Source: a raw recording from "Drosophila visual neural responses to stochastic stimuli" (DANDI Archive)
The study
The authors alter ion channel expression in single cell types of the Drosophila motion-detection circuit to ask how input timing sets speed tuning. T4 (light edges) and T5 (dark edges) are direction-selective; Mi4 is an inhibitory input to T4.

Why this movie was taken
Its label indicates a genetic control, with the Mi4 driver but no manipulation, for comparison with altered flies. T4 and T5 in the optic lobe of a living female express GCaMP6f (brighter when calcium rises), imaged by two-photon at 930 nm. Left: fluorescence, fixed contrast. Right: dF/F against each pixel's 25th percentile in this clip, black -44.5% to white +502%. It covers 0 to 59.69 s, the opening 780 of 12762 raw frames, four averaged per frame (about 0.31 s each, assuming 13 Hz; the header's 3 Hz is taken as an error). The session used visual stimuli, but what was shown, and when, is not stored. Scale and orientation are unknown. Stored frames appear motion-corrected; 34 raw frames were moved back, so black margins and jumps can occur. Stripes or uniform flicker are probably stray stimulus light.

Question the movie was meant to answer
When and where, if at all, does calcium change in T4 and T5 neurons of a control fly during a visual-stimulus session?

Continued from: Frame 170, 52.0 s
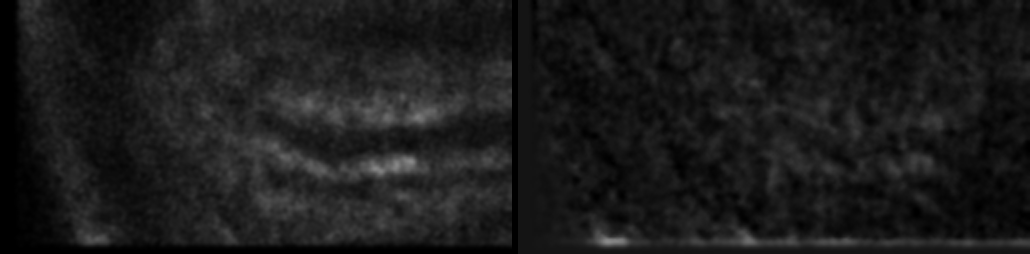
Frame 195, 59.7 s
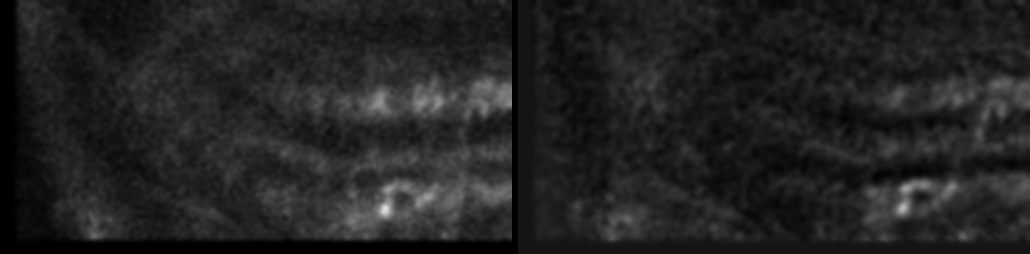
T4/T5 terminals stayed near baseline for about five seconds, then began repeating the response sequence of 8 to 11 s, still under way as the clip ends. Only weak spots rose at 54.2 to 56.0 s. At 56.9 to 57.2 s the edge neuropil and the diagonal process brighten weakly, the outer layer follows by 57.5 s, and by 57.8 s paired boutons light up in the layer bordering the dark gap. From 59.1 s activity in that layer extends away from the bend, and by 59.7 s a ring of very bright boutons has lit up across the gap, while the outer layer has faded.

The same structures respond in nearly the same order as about 49 s earlier, and the background light climbs again at the same point. Spontaneous bursts are unlikely to keep such order, so a repeating visual stimulus probably drives the sequence, with several direction channels on reproducible schedules. The second response is weaker in most layers, which could reflect adaptation, but a change of focal plane cannot be excluded.

The sideways tissue shift near 59 s also recurs at about the same stage, perhaps because the fly moves in response to the stimulus. The long dF/F bands beside dark troughs are largely misalignment, and refocusing may expose the hooked process in the gap. The boutons' raw brightness still favours calcium.

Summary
T4 and T5 neurons compute direction from light and dark edges. From other work, T4 dendrites lie in medulla layer 10, T5 dendrites in lobula layer 1, and their axons form four lobula plate layers (PMC6361130); Mi4 inhibition helps shape T4's response. This control fly's neurons alternated near-baseline calcium with local bouts. Layers on one side of the dark gap responded briefly at about 1 s; those on the other side responded more strongly from 8 s. At 11.4 to 13.2 s activity advanced through the curved neuropil toward the straight layers, with a parallel front in the edge neuropil. A single-layer block stayed active from about 18 to 20.5 s. A second wave followed the same direction at 24.0 to 24.9 s. At 34.2 to 35.4 s a weaker wave ran the opposite way through both the edge and curved neuropil, and one outer-layer pair then stayed active until about 44 s. At 45.8 to 47.7 s a stronger reversed wave entered the curved neuropil, without the edge. Straight layers responded around 49 to 51 s, and from 57 s the 8 s sequence began again.

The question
The movie answers when and where well, and why only partly. Calcium clearly rises in T4/T5 neurons, in localized, repeated bouts rather than uniformly. The 12.6 s frame shows activity in the curved neuropil, edge neuropil and straight layers; 24.6 s shows the curved neuropil with layers on both sides of the gap; 59.7 s shows layers on both sides again. The frames at 0.0 and 41.8 s show near-quiet tissue, the latter with one weak terminal pair. The bouts are probably visually driven: the sequence of 8 to 11 s recurs about 49 s later, and other control flies are active at similar times. Diffuse background, probably stray screen light, rises at about 8 to 13 s, falls at 21 to 27 s, rises at 33 to 37 s, falls at 45 to 51 s and rises again from 57 s, with similar timing in three other controls. Light and dark edges crossing in alternation would fit. Without the stimulus record or layer identity, responses cannot be assigned to a direction or speed, and Mi4's role cannot be judged from a control alone.

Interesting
First, waves ran one way at 12 and 24 s and the other way at 34 and 47 s, each pair made of one light rise and one fall. This fits light and dark edges swept in one direction, then in the reverse. I am confident of the advance and its reversal, less of the stimulus; aligning the recording with stimulus logs would test it.

Second, the edge neuropil carried a front only when the light was rising (12 and 34 s), not when it was falling (24 and 47 s), and its counterpart in another control fly did the same. It is therefore probably the T4 dendritic layer of the medulla. Sorting T4 from T5 by light and dark edges is an established approach (PMC10522332); imaging each type alone would confirm it.

Third, some terminals stayed active for seconds while the screen light was steady (the block at 18 to 20.5 s, the pair from 34.5 to 44 s). Continuing input seems more likely than slow calcium clearance, because both strengthened well after they began. Brief stimuli with simultaneous voltage and calcium imaging could separate the two.

